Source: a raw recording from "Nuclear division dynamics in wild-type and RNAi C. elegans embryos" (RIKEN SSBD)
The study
A collection of 3D time-lapse DIC recordings of early C. elegans embryos, either wild type or with one gene silenced by RNAi, made to measure nuclear division dynamics.

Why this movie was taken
It is one recording of many, and was not chosen for what it shows; it may be uneventful. It shows one embryo after RNAi of lis-1 (T03F6.5). Wild-type (N2) embryos were recorded in the same way for comparison. Imaging is label-free DIC, so there is no fluorescent marker and grey levels do not report any molecule. The six panels are six focal planes of the same embryo, 3.5 µm apart, in reading order; a nucleus can pass from one panel to the next. Scale 0.158 µm per pixel. There are 179 frames, 40 s apart, from 0 to 118.7 min of recording; time since fertilisation is not recorded. Anterior is not marked. Each frame was shrunk and divided by its median brightness, so overall brightness changes between frames cannot be interpreted. Fourteen frames are missing from this copy and appear black. The strength of the gene silencing in this embryo is not stated.

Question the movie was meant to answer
When and where do nuclei appear, move and divide in an early embryo after lis-1 RNAi, and does this differ from wild type?

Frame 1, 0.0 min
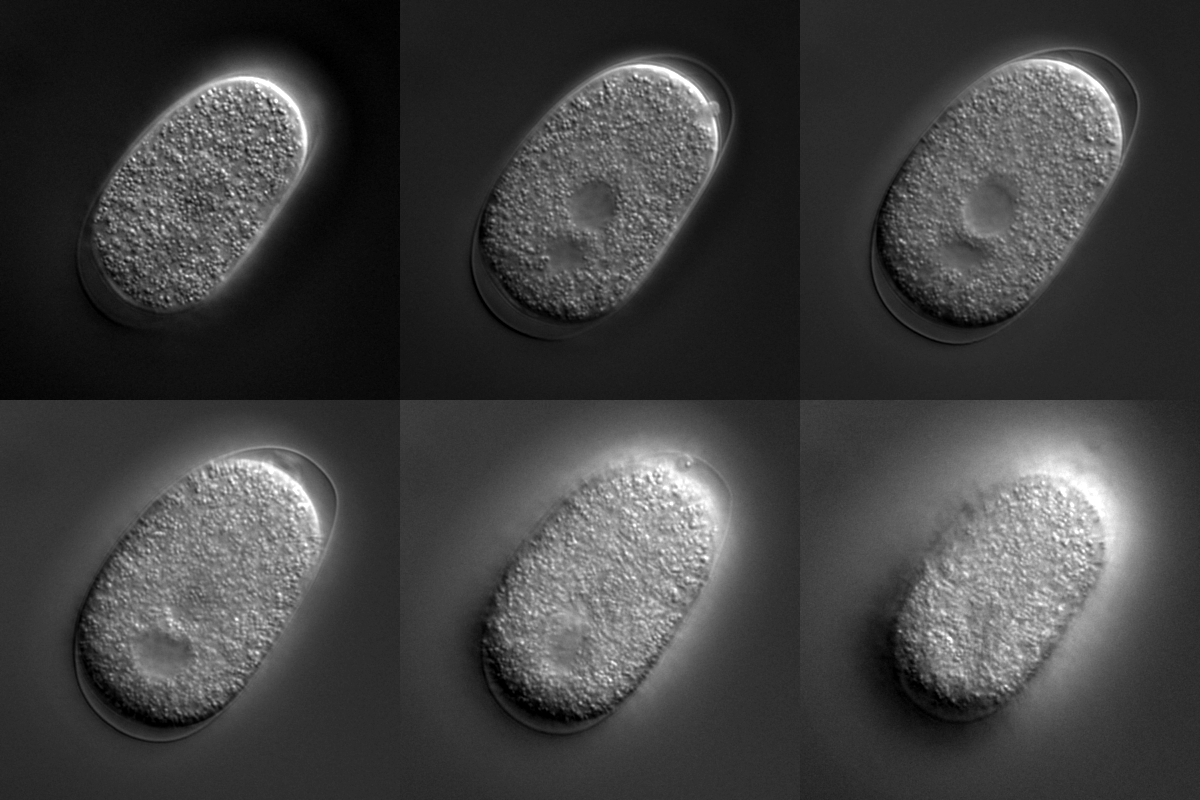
The embryo is a single fertilised *C. elegans* cell inside its eggshell, with oocyte and sperm pronuclei that must meet before the first division. The yolk-granule-packed cytoplasm gives the DIC texture, and the pronuclei stand out as smooth areas because they exclude granules. In wild type, sperm-derived centrosomes grow microtubules, and dynein pulls on these to draw the oocyte pronucleus toward the sperm pronucleus at the posterior. The joined pair then centres and rotates so that the spindle lies along the long axis, and an unequal cleavage makes a larger AB and a smaller P1. LIS-1 is a dynein cofactor, so its loss is known to impair pronuclear migration, centrosome separation, and spindle assembly and positioning. The recording tests which of these steps fail.

The embryo has no cleavage furrow, and both pronuclei are large and round with intact outlines, so it is before nuclear envelope breakdown. They lie close together at different depths, one near mid-length and the other nearer one end. A small body at the opposite end is probably a polar body, which would make that end anterior and the near-central pronucleus the maternal one. If so, the maternal pronucleus has already travelled far, which suggests some dynein activity remains, although cytoplasmic flow could have contributed. Whether the pair has joined is unclear.

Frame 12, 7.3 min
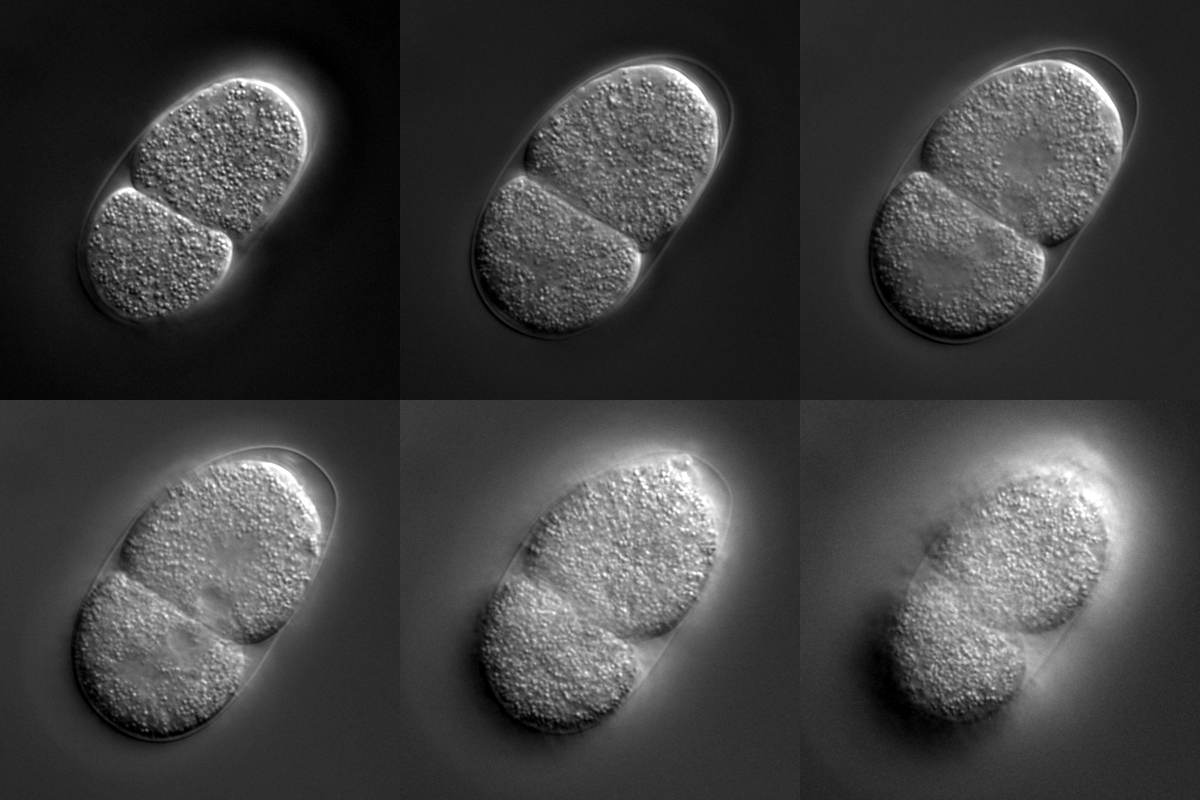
The zygote has completed mitosis and an unequal cleavage. By 1.3 to 2.7 min the pronuclei are smaller and fainter near mid-embryo, and by 4.0 min their outlines are gone, consistent with nuclear envelope breakdown. At 4.0 to 4.7 min, granule-poor zones spread along the long axis, probably the spindle and its asters, from which microtubules exclude yolk. The furrow then cuts in quickly between 4.7 and 6.0 min, and by 7.3 min a boundary separates the cells.

The larger cell lies on the side of the presumed polar body, supporting its identity as AB and the smaller as P1. Polarity and spindle function were therefore sufficient for a near-normal first division. Since strong lis-1 loss is known to disrupt pronuclear migration and spindle assembly, silencing here is probably partial or late. Both daughters contain diffuse granule-poor regions, likely asters and re-forming nuclei. A small separate patch in AB beside the boundary may be a re-forming nucleus; DIC alone cannot show whether chromosomes segregated correctly.

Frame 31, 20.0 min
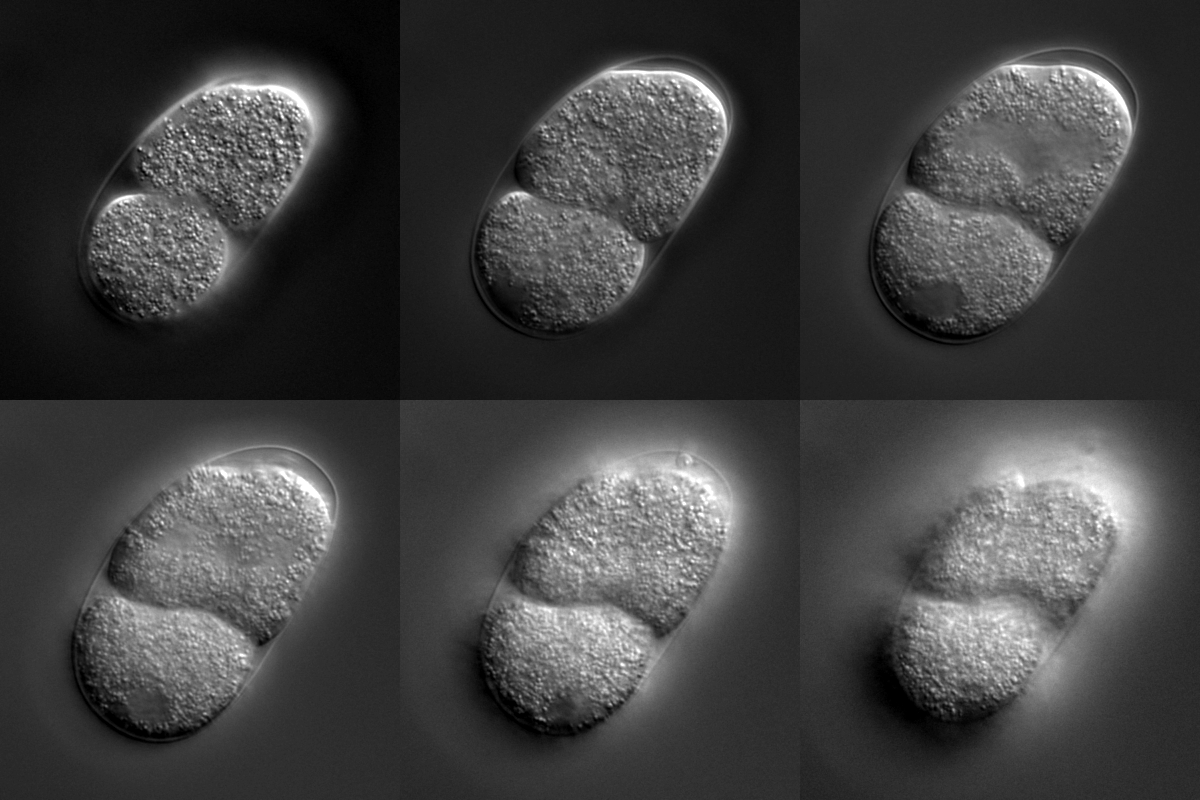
AB has completed interphase and entered mitosis ahead of P1, the order known from wild type. One obvious nucleus re-forms in each daughter, giving no sign of gross chromosome missegregation; the early patch beside the boundary was probably AB's nucleus. Both nuclei swell through 16 min, as expected when nuclear import refills them. AB's nucleus moves from the boundary toward the cell centre and loses its outline around 18 min. By 20 min AB is stretched across the embryo's long axis with a granule-poor band along it, probably an anaphase spindle.

P1's nucleus behaves differently. It forms near the boundary, moves to the posterior cortex between 11 and 13 min and stays there; at 20 min it is smaller and less regular, perhaps nearing envelope breakdown. In wild type, dynein helps centre and rotate P1's nucleus–centrosome complex. Its persistent posterior position fits weakened centring after partial lis-1 loss, but DIC does not resolve the centrosomes, so rotation failure remains unproven.

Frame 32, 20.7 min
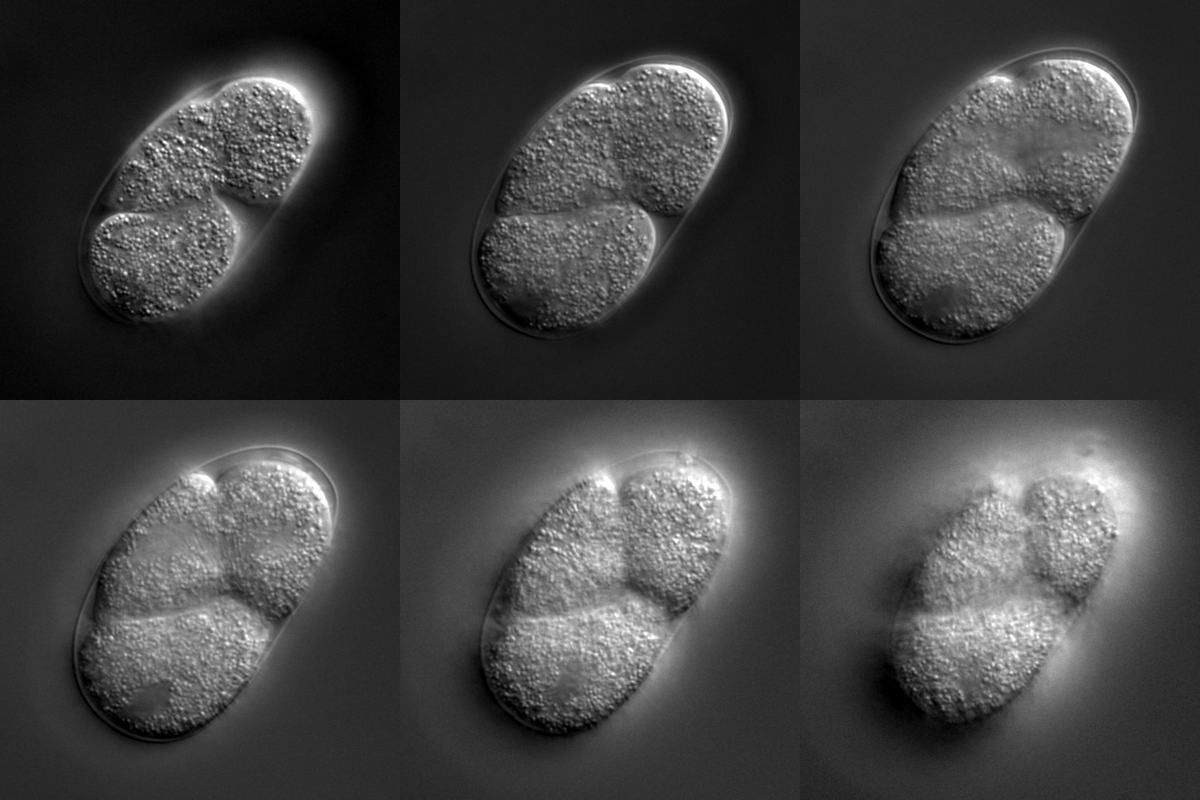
AB is now in cytokinesis, which confirms that the granule-poor band seen at 20.0 min was an anaphase spindle. Within 40 s a furrow has cut in from the eggshell side and from the side facing P1. It shows in all six planes and is deep in the outer ones, while near the middle a granule-poor bridge still joins the two halves, probably the spindle midzone. Signals from midzone and astral microtubules are known to activate RhoA, so that an actomyosin ring contracts at this site. Each half has a granule-poor zone, probably an aster with separated chromosomes.

One daughter lies nearer the anterior end and the other is displaced posteriorly along P1. This resembles the wild-type skew, in which the elongating AB spindle is turned by the confining shell, and would make them ABa and ABp.

P1 has not divided. Its smooth nuclear area remains at the posterior cortex with blurred edges, so envelope breakdown may be near but is not established.

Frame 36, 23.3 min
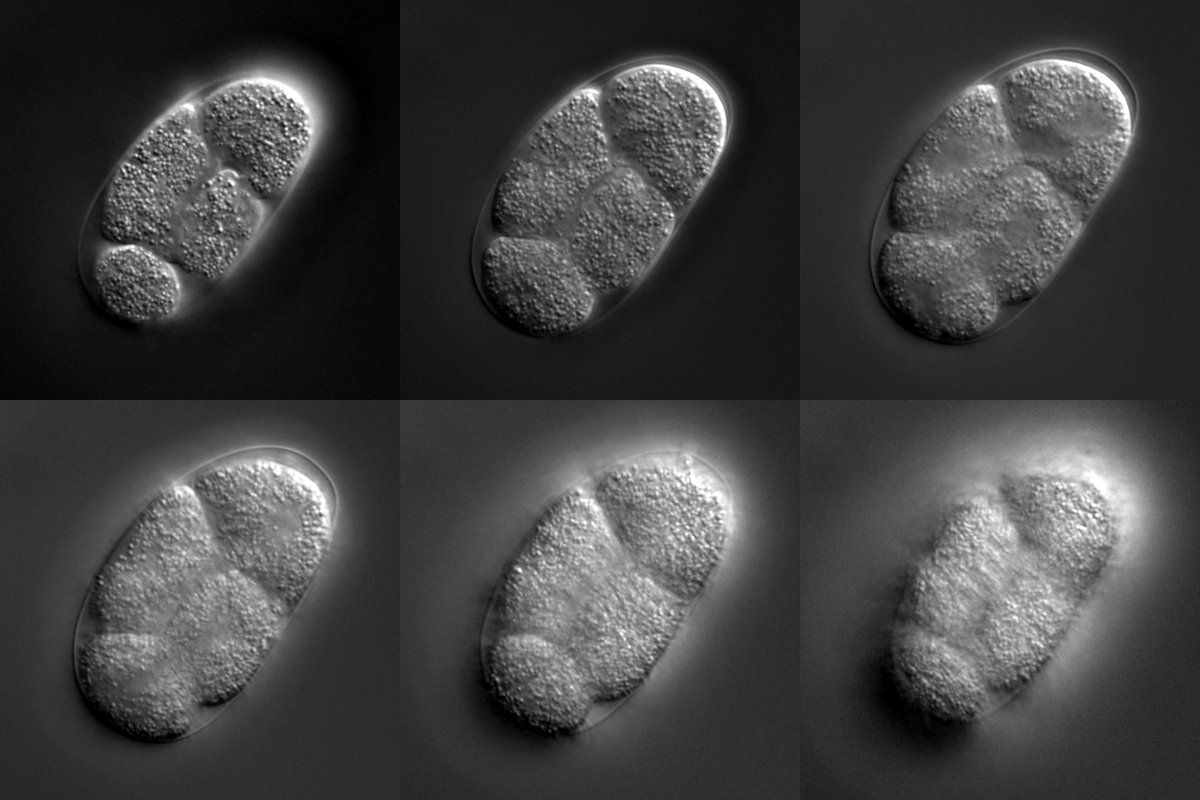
The embryo takes on a four-cell arrangement as AB's furrow spans every plane and P1 divides about two minutes later, a lag resembling wild type. DIC shows a continuous ABa–ABp boundary but cannot show whether abscission has sealed it. P1's smooth nuclear area leaves the posterior cortex and reaches mid-cell between 20.7 and 21.3 min. It then gives way to a granule-poor band along the embryo's long axis by 22.0 to 22.7 min, probably the spindle. A furrow notches P1 at 22.7 min and separates its daughters by 23.3 min.

The smaller daughter at the posterior end is presumably P2. The larger, probably EMS, wedges forward beside ABp until it meets ABa, tilting the ABa–ABp boundary and giving a wild-type-like diamond. P1's asymmetry and longitudinal spindle therefore survived.

This revises my earlier reading: P1's centring was delayed rather than blocked, coming only as the nucleus enters mitosis, and any failure of rotation was not lasting. Cortical pulling by remaining dynein on astral microtubules probably sufficed, which supports partial silencing.

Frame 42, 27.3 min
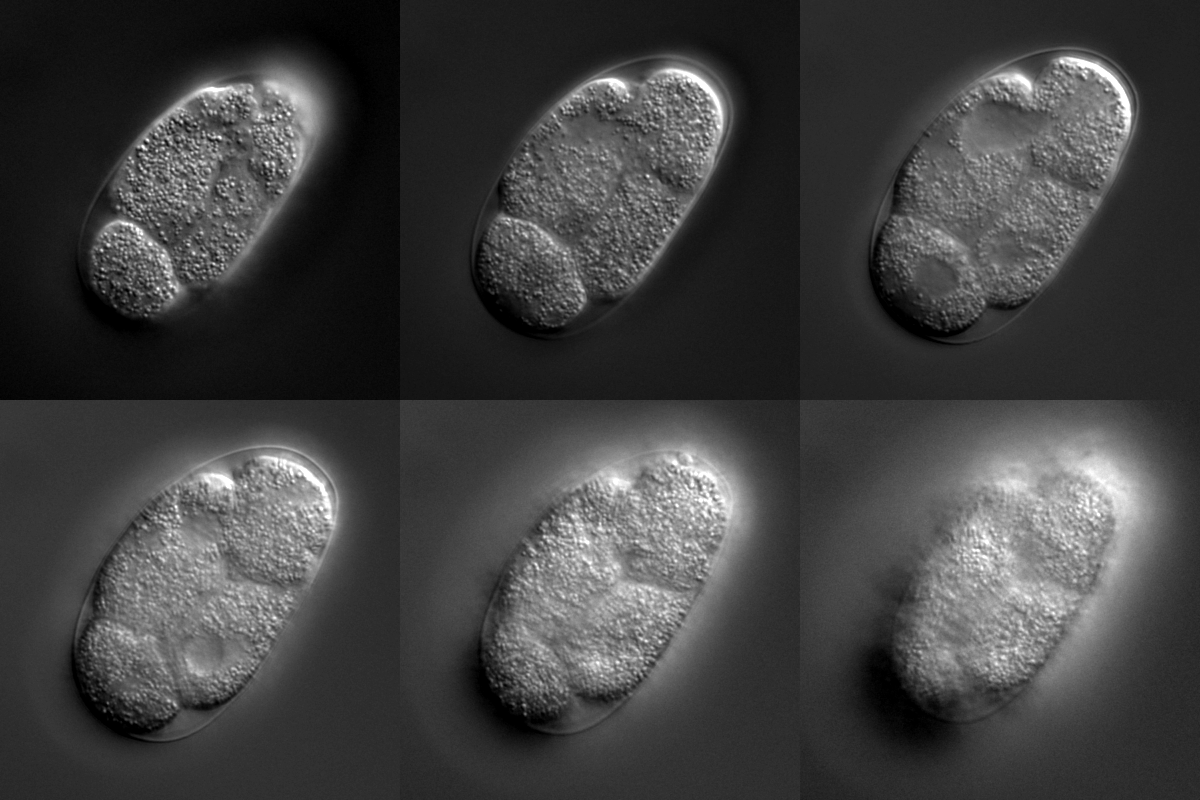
The first AB cytokinesis is probably failing: the ABa–ABp boundary comes apart while P2 and EMS enter interphase. At 24.0 min it still separates the cells, but by 25.3 min it is lost from the upper planes and lobes bulge from the anterior surface. The loss then moves deeper. At 27.3 min only a notch at the eggshell side and faint traces in the deeper planes remain, and a broad granule-poor zone lies just inside the notch. That zone may be mixed cytoplasm, or nuclei and asters coming together; no two clear AB nuclei can be traced. The lobes suggest continued cortical contractility. A tilting boundary or one daughter sliding over the other could mimic part of this.

P2 stays sharply bounded, and round nuclei re-form in P2 and EMS by about 26 min. The EMS–ABp boundary is hard to follow in the upper planes, so its integrity is uncertain.

AB's furrow had probably ingressed without stable abscission. Whether lis-1 loss caused this is unproven.

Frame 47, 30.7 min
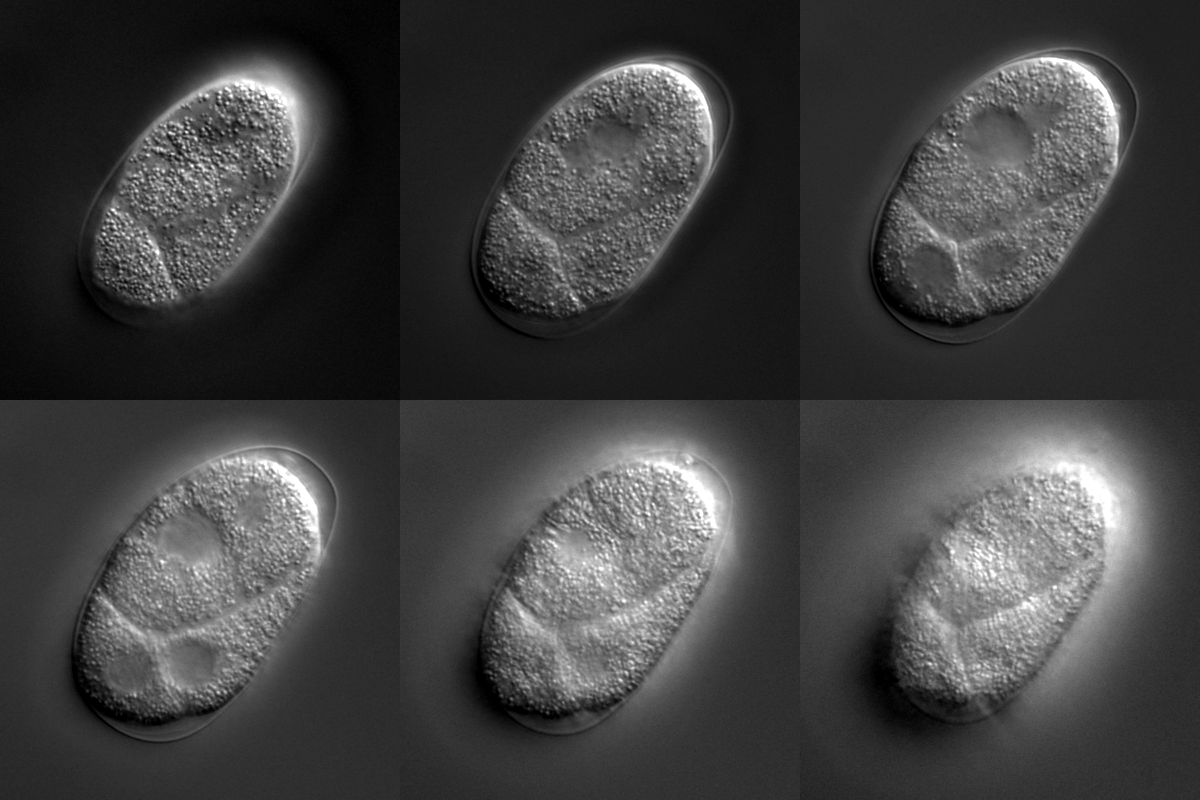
AB's cytokinesis now almost certainly has failed, leaving a three-cell embryo: one large fused AB cell over P2 and EMS. The remaining notch shallows and disappears between 28.0 and 29.3 min, and by 30.7 min no convincing boundary divides AB in any plane. The granule-poor zone inside the notch rounds into a large, smooth-edged nucleus that moves inward, so it was probably nuclear rather than just mixed cytoplasm. A fainter patch toward the anterior end could be a second nucleus; DIC cannot show whether AB is binucleate or has one polyploid nucleus.

EMS is intact, resolving my earlier doubt: its border with AB sharpens through the planes. P2 changes from rounded to flattened against its neighbours, probably as cortical tension relaxes in interphase and adhesion widens the contacts. The P2 and EMS nuclei now flank their shared border. The fused AB also smooths and draws back from the anterior eggshell, perhaps through cortical contraction.

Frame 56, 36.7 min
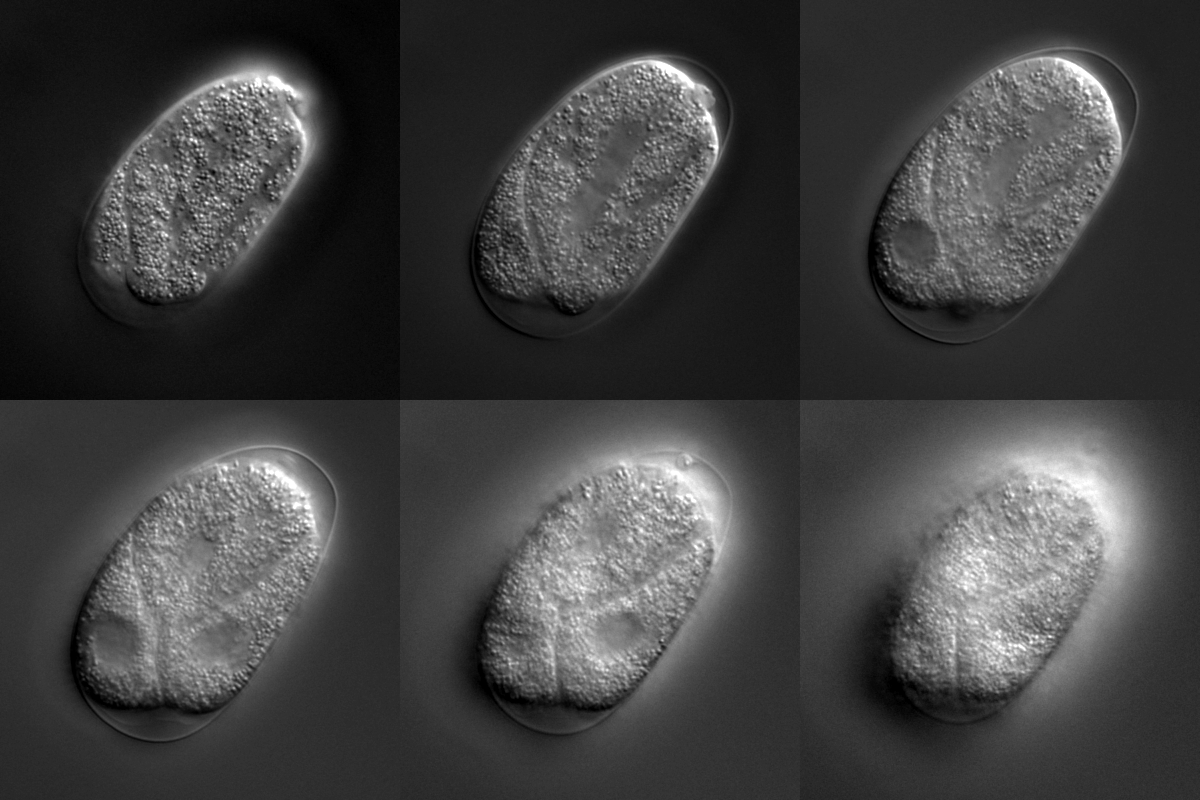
The fused AB has entered mitosis without having divided, so its nuclear cycle continues despite failed cytokinesis. Its large nucleus is smooth-edged at 32.0 min, blurs by 32.7 min and has lost its outline by 34.7 min, consistent with nuclear envelope breakdown. By 36.7 min granule-poor zones extend along the long axis, with a faint line crossing between them, probably a spindle near metaphase or anaphase. Breakdown comes about 16 min after AB's previous one, slightly longer than the roughly 13 to 15 min between the same breakdowns in wild-type embryos recorded in this way, and there is still no furrow. A failed cytokinesis should leave extra centrosomes and chromosomes, so attaching and aligning them could slow this mitosis. The branching clear zones could mean a multipolar spindle, but DIC does not resolve poles.

P2 and EMS remain in interphase with round nuclei, which have moved apart from their shared border. AB dividing first fits the wild-type order, suggesting its faster timing survives fusion. The smaller posterior cell, probably P2, spreads forward along AB's flank as AB elongates and narrows posteriorly. AB's border with EMS becomes steeper and hard to follow in upper planes; deeper planes still show it, so fusion is not established.

